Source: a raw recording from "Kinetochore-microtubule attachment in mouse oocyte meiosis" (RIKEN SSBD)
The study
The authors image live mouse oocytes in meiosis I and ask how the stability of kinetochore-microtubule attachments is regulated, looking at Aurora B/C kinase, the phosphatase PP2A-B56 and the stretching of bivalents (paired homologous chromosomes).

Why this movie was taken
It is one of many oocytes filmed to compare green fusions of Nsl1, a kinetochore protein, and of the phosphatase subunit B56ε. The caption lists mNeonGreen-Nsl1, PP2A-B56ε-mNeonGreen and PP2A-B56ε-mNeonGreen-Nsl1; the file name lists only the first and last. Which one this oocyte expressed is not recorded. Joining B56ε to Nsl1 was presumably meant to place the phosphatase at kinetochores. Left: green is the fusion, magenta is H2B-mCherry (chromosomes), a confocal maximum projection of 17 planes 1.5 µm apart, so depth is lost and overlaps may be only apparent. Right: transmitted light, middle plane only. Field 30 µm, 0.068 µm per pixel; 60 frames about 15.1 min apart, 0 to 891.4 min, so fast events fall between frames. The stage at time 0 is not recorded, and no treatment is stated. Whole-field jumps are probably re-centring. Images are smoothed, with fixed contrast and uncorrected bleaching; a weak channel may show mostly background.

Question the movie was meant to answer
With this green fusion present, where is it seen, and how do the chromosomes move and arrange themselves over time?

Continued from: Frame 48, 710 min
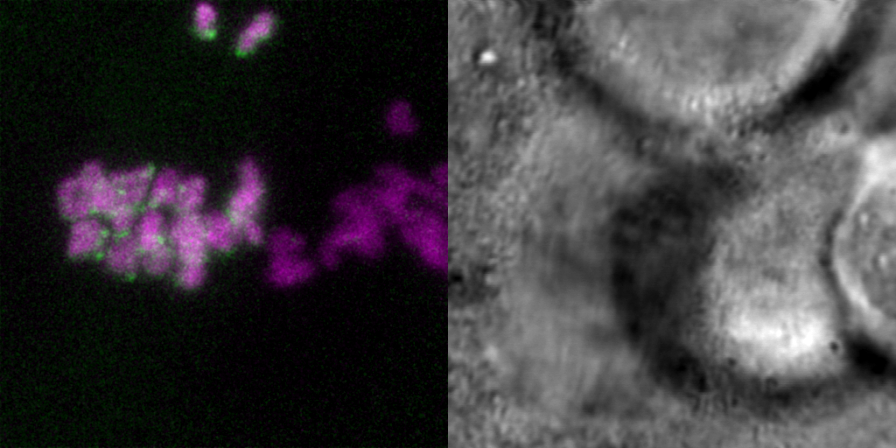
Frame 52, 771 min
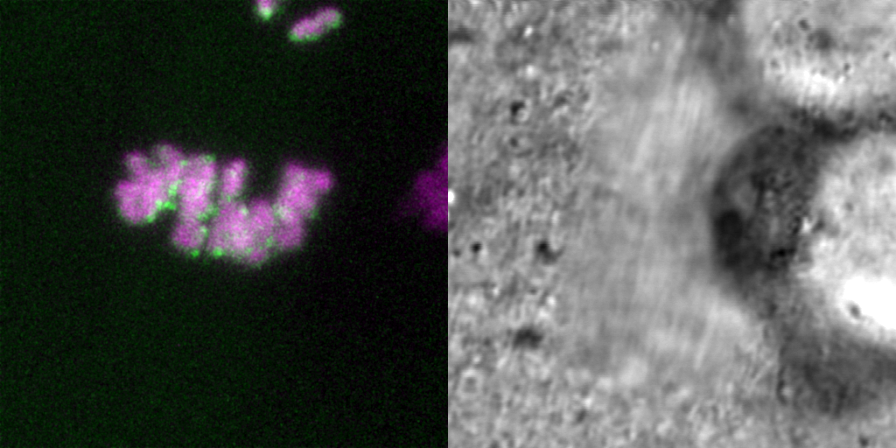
The oocyte is still holding its metaphase II-like plate, about two hours after it formed, and no halves have separated, which strengthens the case for arrest. The plate is dynamic: it broke into a notched zigzag by 725 min, one group of chromosomes jutted about 2 µm from one face at 740 min and another from the opposite face at 755 min, and both were largely drawn back by 771 min, leaving a band about 15 by 8 µm. Kinetochores are probably being shifted by unequal pulls and then recentred, although spindle tilting could mimic part of this.

Clearer striations now cross the plate almost at right angles, supporting a bipolar spindle. The two off-plate chromosomes stay about 8–9 µm from it, probably near one pole. One keeps swivelling, so its attachment still looks uncorrected. Both retain bright fusion foci.

The polar body chromatin, lacking foci, has drawn away from the plate and mostly left view, confirming that it is separate.

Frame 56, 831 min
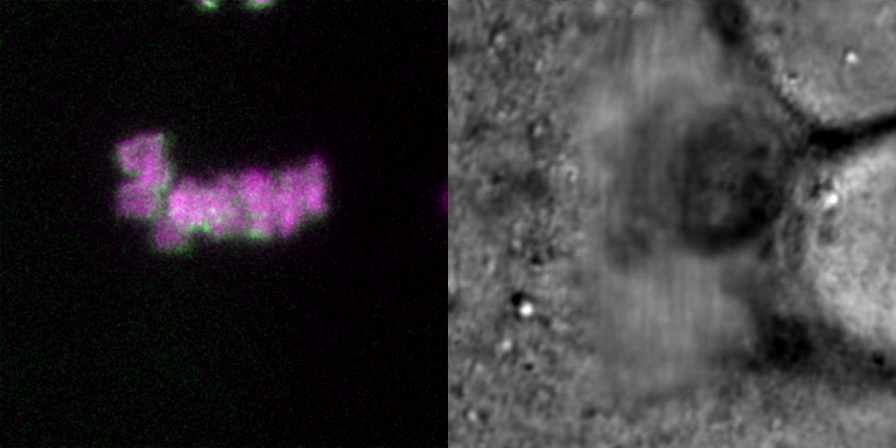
The oocyte is tightening most of its metaphase II plate, after a looser spell in which chromosomes kept shifting along the spindle. From 786 to 816 min single chromosomes and small groups jutted from both faces, and by 816 min a gap isolated the group at one end. Several protruding chromosomes had fusion foci at their outer tips at 801 min, suggesting kinetochores leading them poleward. By 831 min most chromosomes had packed into a straight band about 10 by 5 µm, the isolated group included. The rapid narrowing suggests balanced pulling, though a turn toward edge-on view could contribute.

Alignment remains incomplete: several chromosomes at the other end extend along the spindle axis, and the two off-plate ones are still about 10 µm away, again in view. Striations still cross the band, and no halves have separated, so arrest remains the best reading. Foci are now harder to pick out, but the fusion is not fading: its signal along whole chromosomes stays strong and masks them, and tighter packing or focus may add to the blur.

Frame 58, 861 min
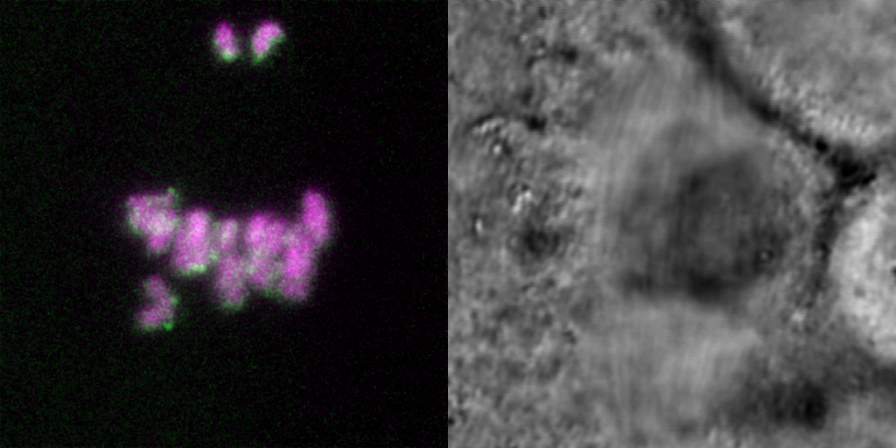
The oocyte has lost the tight alignment seen at 831 min, so that narrowing was a passing phase of chromosome oscillation rather than completed congression. The plate loosened by 846 min, and by 861 min it is a ragged band about 14 by 8 µm with gaps between individual chromosomes. One chromosome or small group at its end progressively detached and now lies about 4 µm from the plate's midline. Its brightest fusion focus is at the outer tip, so its kinetochore is probably leading it poleward; other chromosomes also carry foci on that face. Their opposing pulls appear unbalanced, although spindle tilt may exaggerate the disorder.

The two off-plate chromosomes remain about 10 µm from the opposite face, with foci mainly toward the plate. They may lie at or beyond a pole, attached only to it, but could equally be unattached. Striations persist and no two sets separate, so this is individual misalignment within probable metaphase II arrest, not anaphase.

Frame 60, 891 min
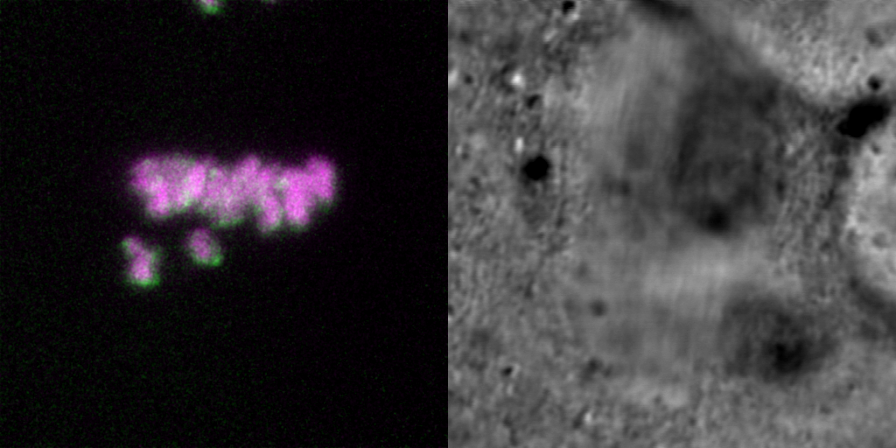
The oocyte is drawing most chromosomes back into its metaphase II plate while losing another from the same face, so alignment still fluctuates. The ragged band became two loose rows by 876 min, then packed into a band about 14 by 5 µm by 891 min. As it tightened, a second chromosome separated and now lies about 4 µm from the midline; the earlier outlier remains about 5 µm away. Both carry their brightest fusion foci on the side away from the plate, suggesting kinetochores pulled mainly toward that pole. The earlier outlier also has a weak focus at its plate-facing end, so its sister kinetochores may be attached unequally; single, prematurely separated chromatids are another possibility.

The two polar chromosomes remain about 10 µm beyond the opposite face, now mostly out of view. Four hours after the plate formed, striations persist and no halves have separated, so the recording ends in probable metaphase II arrest with incomplete alignment. The fusion remains at kinetochores and now also covers whole chromosomes more strongly than at any earlier stage, perhaps because chromatin binds more of it in meiosis II; which construct this oocyte expressed stays unresolved.

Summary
A mouse oocyte's kinetochores link condensed chromosomes to a spindle built without centrioles, and balanced pulling aligns them. This oocyte left prophase arrest at the start of the movie, and its nuclear envelope broke down between 15 and 30 min. Bivalents resolved by 45 min, scattered, and formed a probable prometaphase belt by 76 min. After repeated rearrangements, most stretched along a common axis by 196 min, suggesting biorientation and tension resisted by chiasmata. Anaphase I began between 302 and 317 min, 4.5–5 h after breakdown, although one bivalent was still off the band at 302 min; some chromosomes then trailed.

Fusion concentrated in a midbody-like structure as the polar body probably formed. The probable oocyte set opened from 393 min without decondensing, fitting prometaphase II, then overlapped the polar body's set in projection. The polar body split by 499 min, and its chromatin later merged and clumped. The oocyte's chromosomes formed a metaphase II-like plate by 650 min. It fluctuated until 891 min without anaphase II, consistent with arrest.

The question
The movie answers partly. The fusion marks centromeric foci at 0 min, briefly fills the nucleus at 15 min, then sits at chromosome ends where kinetochores belong (60–302 min). It also marks the midzone and midbody-like structure (317–453 min). In meiosis II it stays on oocyte kinetochores and increasingly coats whole chromosomes, until by 891 min this signal partly masks the foci. Chromosome movement is clear in outline: belt at 76 min, stretched band at 196 min, separation at 317 min, plate at 650 min, outliers at 891 min. Equal segregation cannot be judged. With the construct unrecorded, no identified control and no labelled microtubules, one oocyte cannot show whether kinetochore phosphatase affects attachment or alignment.

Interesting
1. The fusion formed a bright, H2B-free disc after anaphase I (332–408 min), later a ring and a cap at the neck; midbody proteins form rings and caps in mouse oocytes (PMC10602078). A second oocyte filmed the same day formed such a disc, also entering anaphase about 4.5 h after envelope breakdown; two others showed no such disc and took about 7 h. The disc and early anaphase may therefore follow the construct, perhaps B56ε-Nsl1, but four oocytes of unknown identity cannot prove it. Compare Nsl1 alone, B56ε-Nsl1 and a binding-dead B56ε, with labelled tubulin and a midbody marker.

2. Two oocyte chromosomes stayed about 7–10 µm off the plate, probably from before 604 min to the end, and two others separated by 891 min, apparently led by kinetochores. Faulty attachments, aneuploidy or single chromatids could explain this. Misalignment is well supported; its cause is not. Fix oocytes after cold treatment, stain microtubules and kinetochores, and count chromosomes and sister kinetochores.

3. Fusion along whole oocyte chromosomes rose about fourfold above its surroundings from 438 to 891 min on the display scale, against about 1.6-fold for H2B. Polar body chromatin showed almost none and lost visible foci, so leakage from H2B is unlikely; the two cells' cell-cycle states may have diverged, or the polar body was degenerating. The rise is clear in direction, though tighter packing may inflate it. Test with a free mNeonGreen control, a CDK1 activity sensor, lamin staining and a cell-death marker.

